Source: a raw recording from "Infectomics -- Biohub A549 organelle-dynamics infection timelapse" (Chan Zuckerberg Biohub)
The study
Live A549 human lung adenocarcinoma cells carrying fluorescent organelle reporters are imaged in 3D over time on Mantis, a correlative label-free and light-sheet microscope, with or without virus. With this marker, nine Zika fields (MOI 5, well B2) and nine uninfected fields (well A2) were filmed.

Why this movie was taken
It is one field of a systematic collection pairing organelle and infection reporters with label-free imaging; it was not chosen for what it shows. Top panel: light-sheet fluorescence, green = TOMM20 (mitochondria), magenta = mCherry viral infection sensor. From general knowledge, not the record, such flavivirus sensors are anchored in the endoplasmic reticulum and move into the nucleus once cut by the viral protease. Bottom panel: label-free phase of the same field, one plane. 55 frames, 30 min apart, from 3 h to 30 h after infection (taking the archive's 'hours post perturbation' as the first frame); 0.186 µm per pixel. Fluorescence is a projection that may not span the whole cell depth, shown at gamma 0.7 with fixed contrast; the brightest parts can saturate. Bleaching, drift and focus are uncorrected. Fields of one well may overlap, so they are not independent replicates.

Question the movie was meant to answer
After Zika virus is added, do sensor signal, mitochondria and cell shape change, when, and in which cells?

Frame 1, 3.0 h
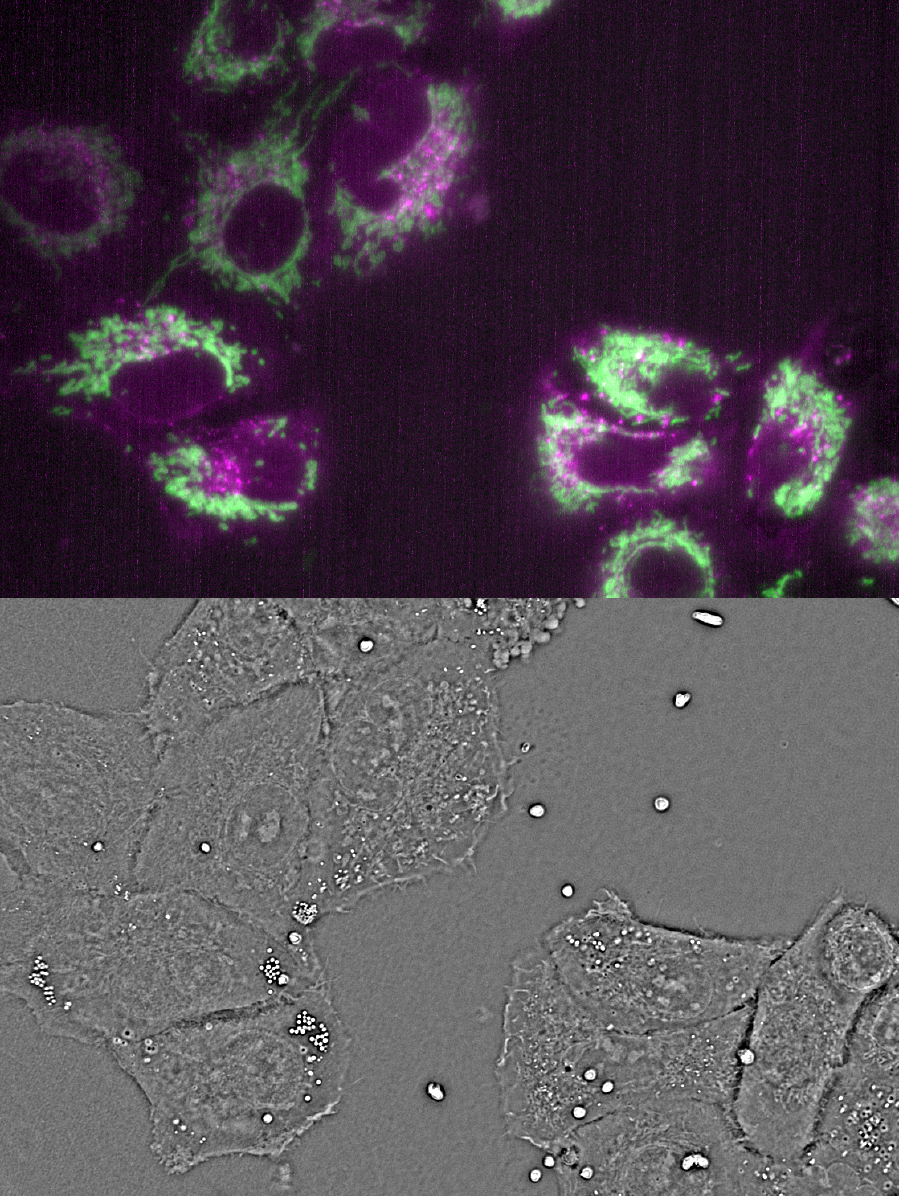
These A549 lung epithelial cells have been exposed to Zika at MOI 5 and still look like an intact, uninfected-looking culture. They lie flat in two islands with bare substrate between them, have thin ruffled or spiky free edges, and keep close contact with their neighbours. Nuclei with distinct nucleoli show in phase. One small, rounded cell in the smaller island is an exception, and its cause cannot be told from one frame.

TOMM20, in the mitochondrial outer membrane, shows networks of short tubules packed around the nucleus, often heavier on one side, with a few long strands reaching outward. The network's form varies between cells before any visible viral effect, so each cell is its own best baseline.

Zika is known to enter by endocytosis, translate its polyprotein at the ER and cut it with NS2B-NS3. If the sensor works as such reporters usually do, that protease would free mCherry to enter the nucleus. Here mCherry is mostly faint cytoplasmic haze and perinuclear puncta, probably reporter in lysosomes or aggregates, while nuclei stay dim. No cell yet shows clear protease activity, as expected at 3 h, when little viral protein should exist. The test is which nuclei fill, when, and whether mitochondria and shape change before or after.

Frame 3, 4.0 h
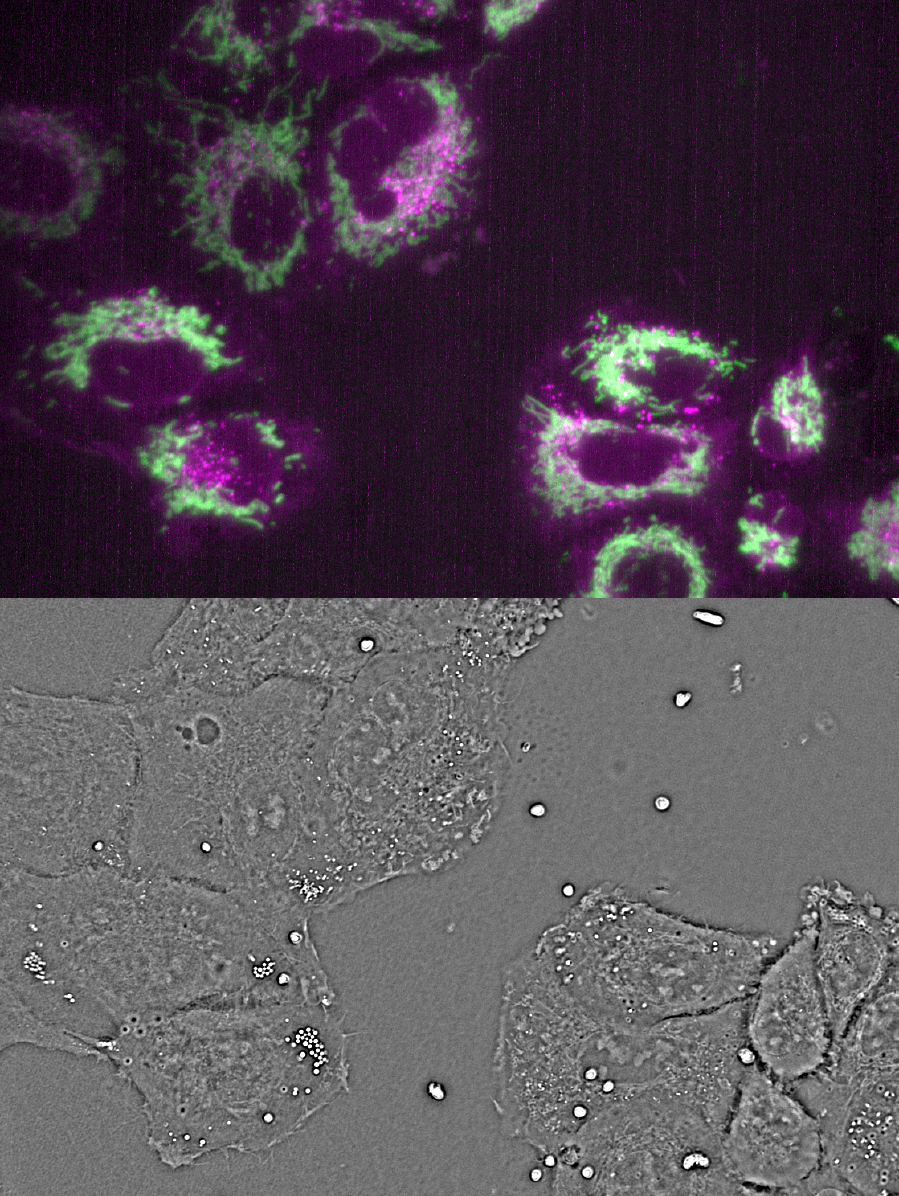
One A549 cell in the smaller island has divided, so at least this cell can complete mitosis after virus exposure. The tall cell, flat at 3 h, became two touching round daughters by 3.5 h; by 4 h they have flattened into small, separate, angular cells. Both inherited mitochondria: TOMM20 goes from small rings and fragments in the rounded daughters to compact clumps beside each nucleus, probably as microtubules regather the organelles. This rounding and compaction is division, not a viral effect.

The neighbouring rounded cell also becomes more elongated and angular, which argues against it dying at 3 h.

In the larger island, one cell's mitochondria loosen into longer, more spread tubules, while a large vacuole, possibly a macropinosome, appears nearby. Such remodelling also occurs in healthy cells and cannot be pinned on Zika here. mCherry remains mainly in perinuclear puncta and faint haze, without clear nuclear filling, including in the daughters, so protease activity is still not evident.

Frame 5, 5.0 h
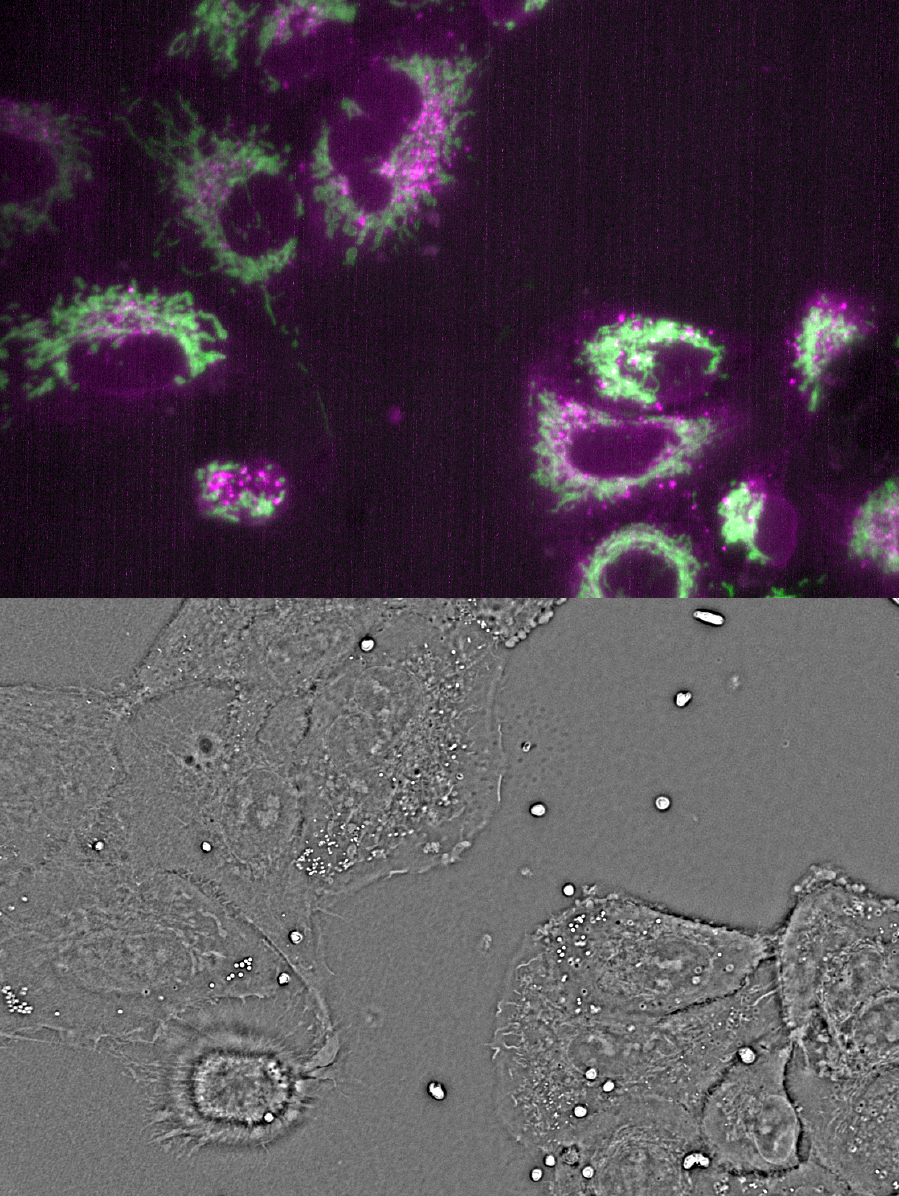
One A549 cell at the free edge of the larger island has rounded up between 4.5 and 5.0 h, most likely entering mitosis. It was flat and well spread at 4.5 h; half an hour later its body is compact, ringed by radiating retraction fibres that mark its former footprint. Its mitochondria shorten and mix with mCherry puncta across the cell, with no clear nuclear void, as expected if the envelope has broken down. Early detachment or death is still possible; two daughters in the next frames would settle it.

The cell above now sends a thin process along the island margin, carrying a long, fine mitochondrial strand, probably along microtubules.

The earlier daughters continue to respread. The lower one keeps its mitochondria clumped beside the nucleus, which has a faint mCherry haze, slightly clearer than before. Reporter trapped during nuclear reassembly or cell thickness could explain this, so it is not yet evidence of protease. Other nuclei stay dim.

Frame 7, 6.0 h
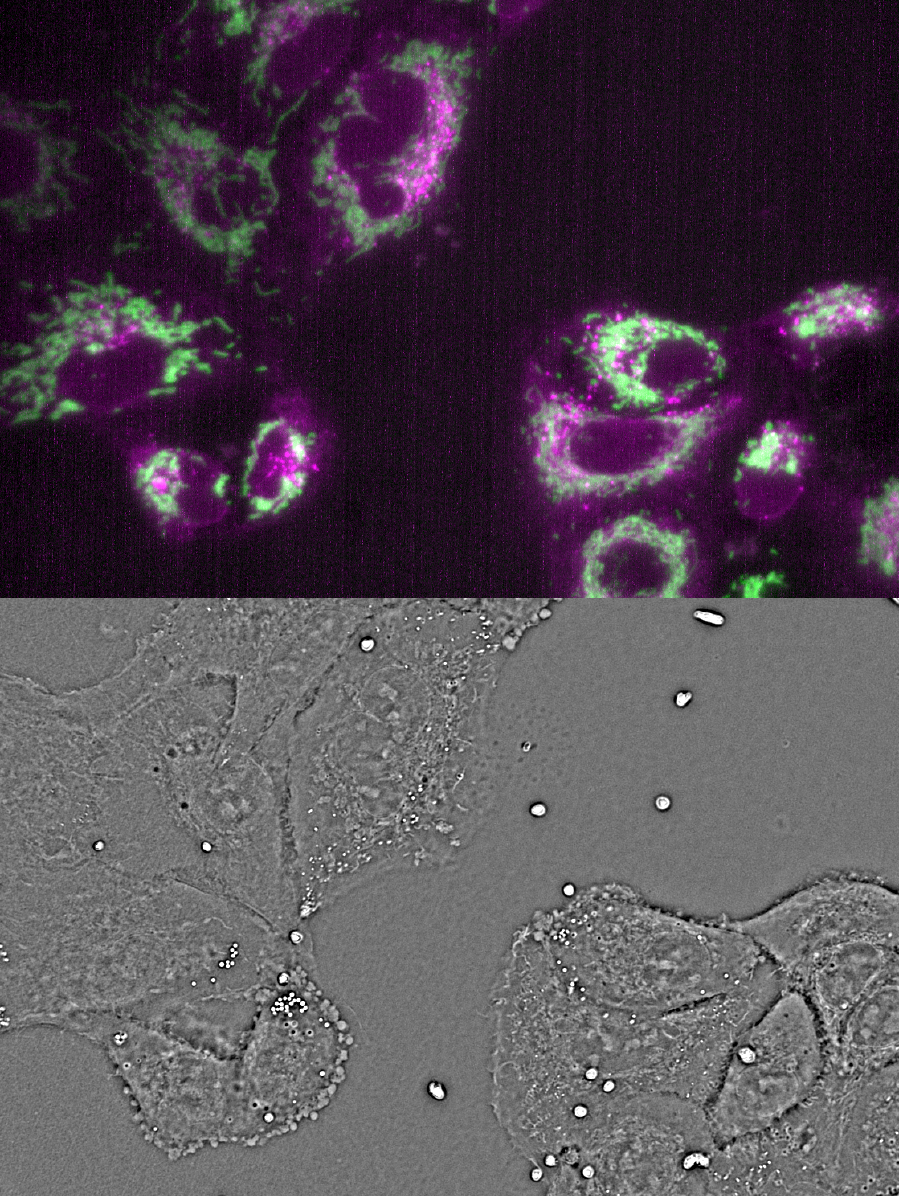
The cell that rounded at the island edge was in mitosis: by 5.5 h it had become two daughters, so the alternative of early death can be dropped. They respread within half an hour, probably re-adhering over the parent's old footprint, and by 6.0 h are broad, touching cells that have rejoined the island. Small blebs stud their outer rim, as is common when cortical tension relaxes after division. TOMM20 marks mitochondria in both, wrapped around one nucleus and gathered beside the other, with mCherry puncta inherited by each.

One new daughter now has the same faint nuclear mCherry haze as the earlier daughter, whose haze persists while its mitochondria swing around the nucleus. Its recurrence after a second division favours reporter trapping or cell thickness over protease, without excluding cleavage.

The fine mitochondrial strand in the neighbouring cell's process is gone, probably withdrawn or broken. Other nuclei show no clear filling.

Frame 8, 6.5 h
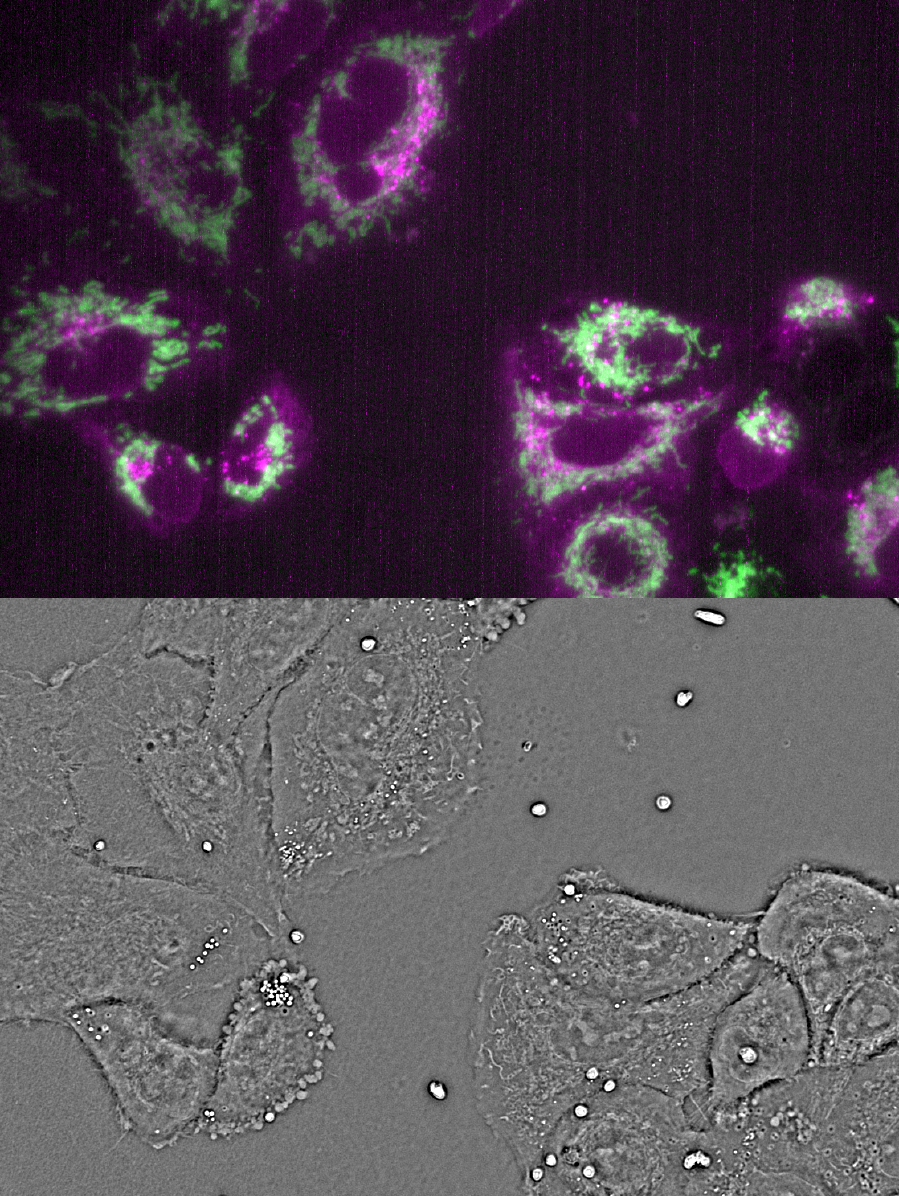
The recently divided cells keep settling into interphase, and the nuclear mCherry haze in one daughter from each pair is becoming clearer. In the smaller island, that daughter's nucleus now stands out as a smooth, evenly filled disc, rounder than before, with its mitochondria still clumped at one pole. Its counterpart in the larger island also shows a fuller nuclear disc as its mitochondria draw aside. Post-mitotic nuclear expansion and carried-over reporter could explain this, but simple trapping should not keep rising, so these two nuclei deserve watching for early protease activity. Undivided cells still have dim nuclei.

The larger island's daughters diverge: one has a smoother edge, while its sister keeps a rim of blebs, so cortical recovery is probably slower there.

In the smaller island, neighbours close the gaps around the daughter. The cell at the free edge keeps a tubular mitochondrial network, now stretched toward its corners. Both islands shift together, probably by stage drift, so this is not migration.

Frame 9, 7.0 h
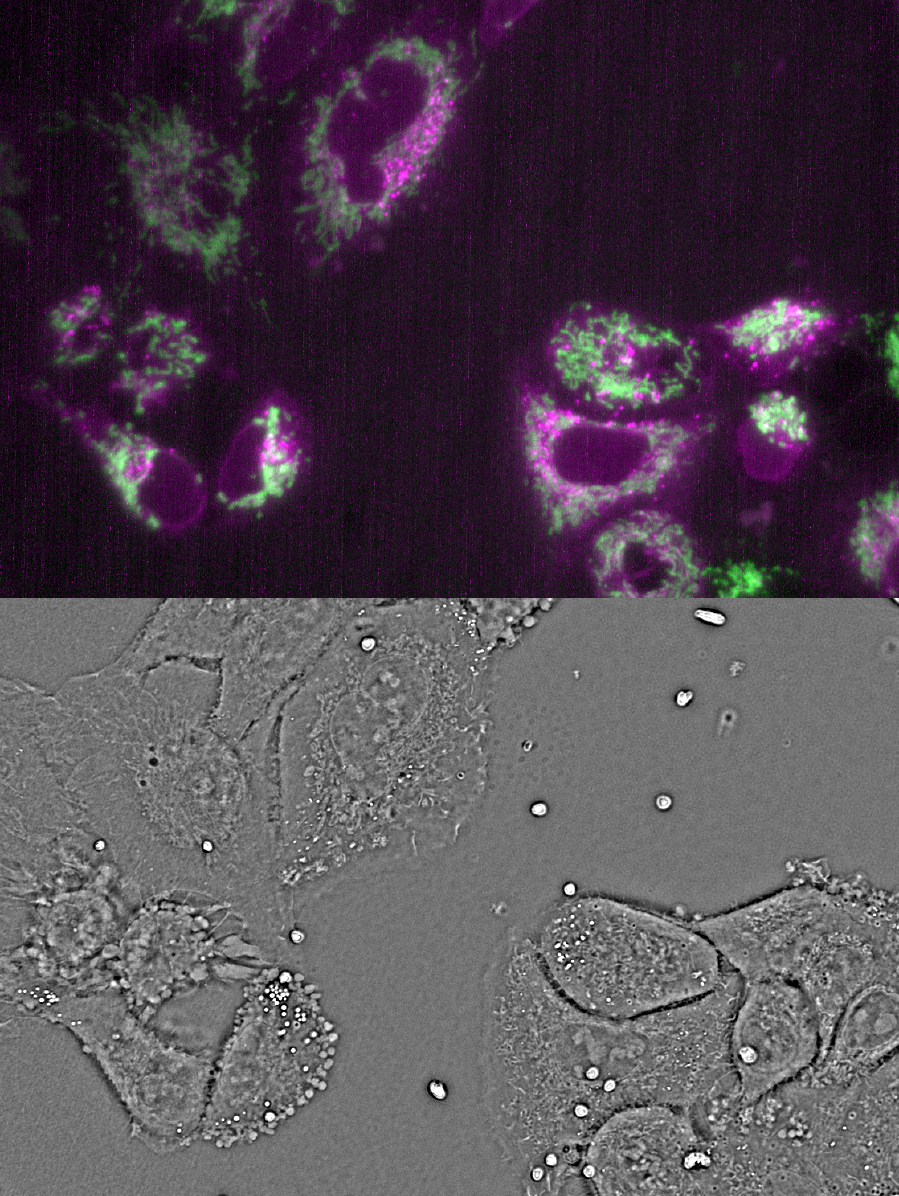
A third A549 division has run through within this half-hour, so cells are still cycling 7 h after virus exposure. The flat cell beside the larger island's recent daughters still had a clear nucleus at 6.5 h, though its mitochondria were already short, separate tubules, possibly preparing for mitosis. Now two rounded, blebbing daughters lie side by side, each with its own share of TOMM20-marked mitochondria and mCherry puncta. The parent's withdrawal has opened a gap of bare substrate beside the older daughters.

Of those older daughters, one extends a thin process past the new pair, while its sister's mitochondria gather to one side and expose a hazy nucleus too. In the smaller island, the daughter's hazy nucleus no longer clearly brightens. Haze in both sisters, and this plateau, favour a post-division effect over rising protease activity.

The small island's upper cell has drawn in to a compact oval, its mitochondria loosened into separate tubules. It may be nearing mitosis, but contraction alone is possible.

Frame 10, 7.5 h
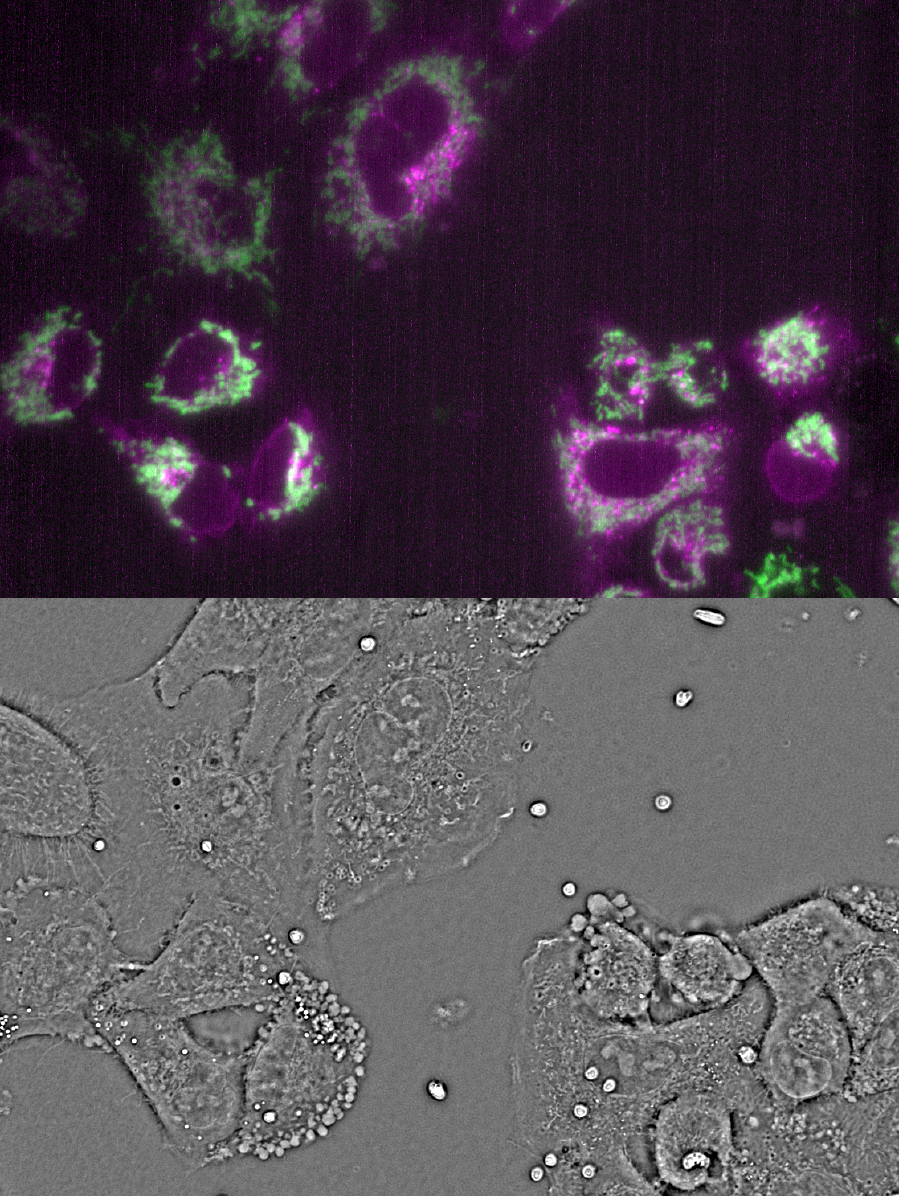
The small island's contracted upper cell was indeed entering mitosis. Within this half-hour it has become two rounded, blebbing daughters, the fourth division seen so far. TOMM20-marked mitochondria still reach into the narrow contact between them, so they are probably in late cytokinesis with the bridge not yet cut. A ring-shaped cell lower in this island is suddenly smaller, with mitochondria now also at the field edge below; another division is possible, but the view is cut off.

The larger island's third pair has already flattened, closing much of the gap beside it. Their mitochondria have lengthened and wrap clear new nuclei, which show only weak mCherry haze. At the island's far edge, another cell has drawn in, trailing retraction fibres, probably rounding for mitosis.

The earlier small-island daughter's nucleus is larger and rounder, without clearly brightening. This fits post-mitotic nuclear growth better than accumulating cleaved sensor, though low protease activity remains possible.

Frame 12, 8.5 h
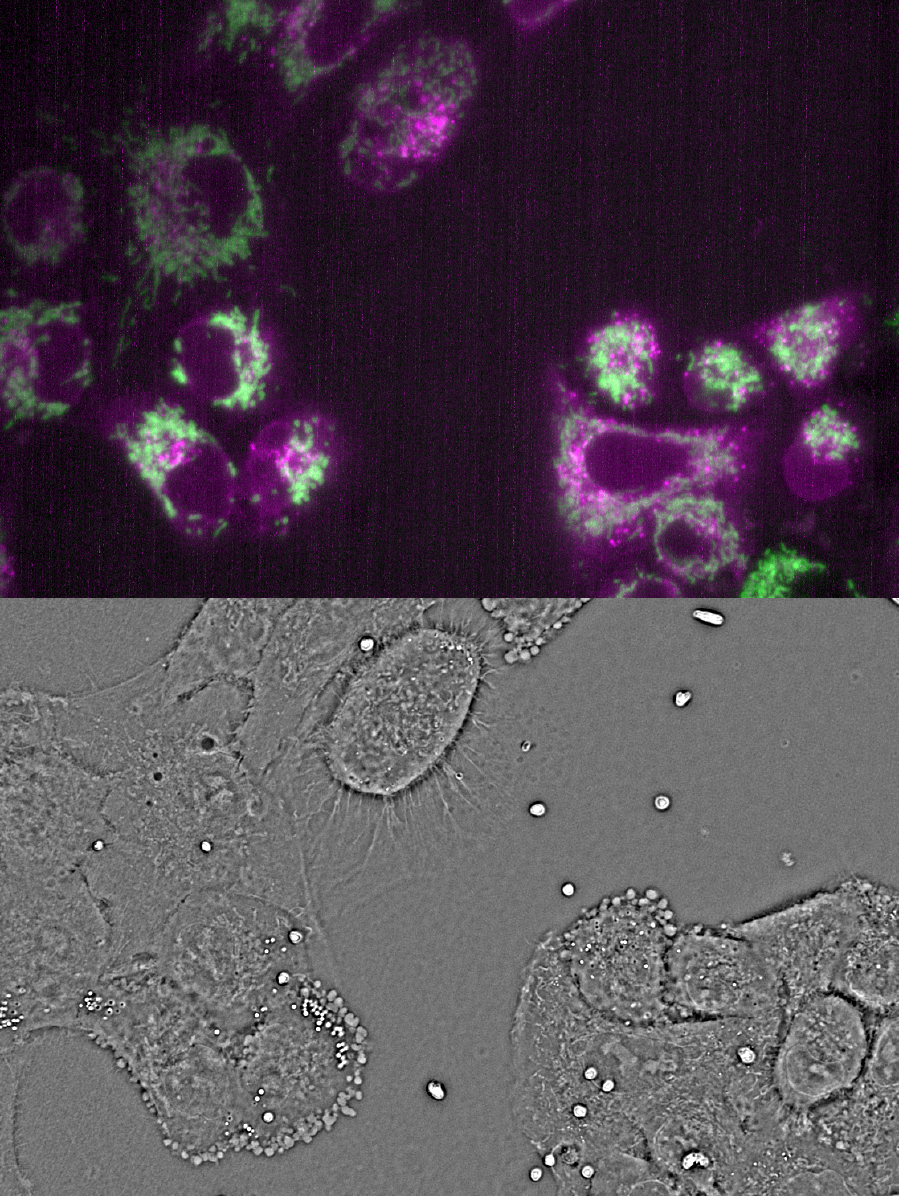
A549 cells are still entering and leaving mitosis at 8.5 h. The large edge cell of the larger island stays flat through 8.0 h, then rounds within half an hour, leaving radiating retraction fibres. Its mitochondria and mCherry puncta now fill the former nuclear space, suggesting envelope breakdown. That nucleus looked partitioned into unequal lobes beforehand, so it may be polyploid and divide abnormally.

The far-edge cell that had drawn in became a small round cell by 8.0 h, then respread around a clear nucleus. This fits division, though a sister is not clearly visible. In the small island, TOMM20 no longer bridges the newest daughters; their mitochondria compact beside or over the reforming nuclei. The ring-shaped cell below also flattens.

In the larger island's older pair, blebs now also line the previously smooth sister, so slow post-mitotic recovery alone no longer explains them; ongoing cortical contractility or stress is possible. Nuclear mCherry haze persists without clear brightening, so protease activity remains unproven.

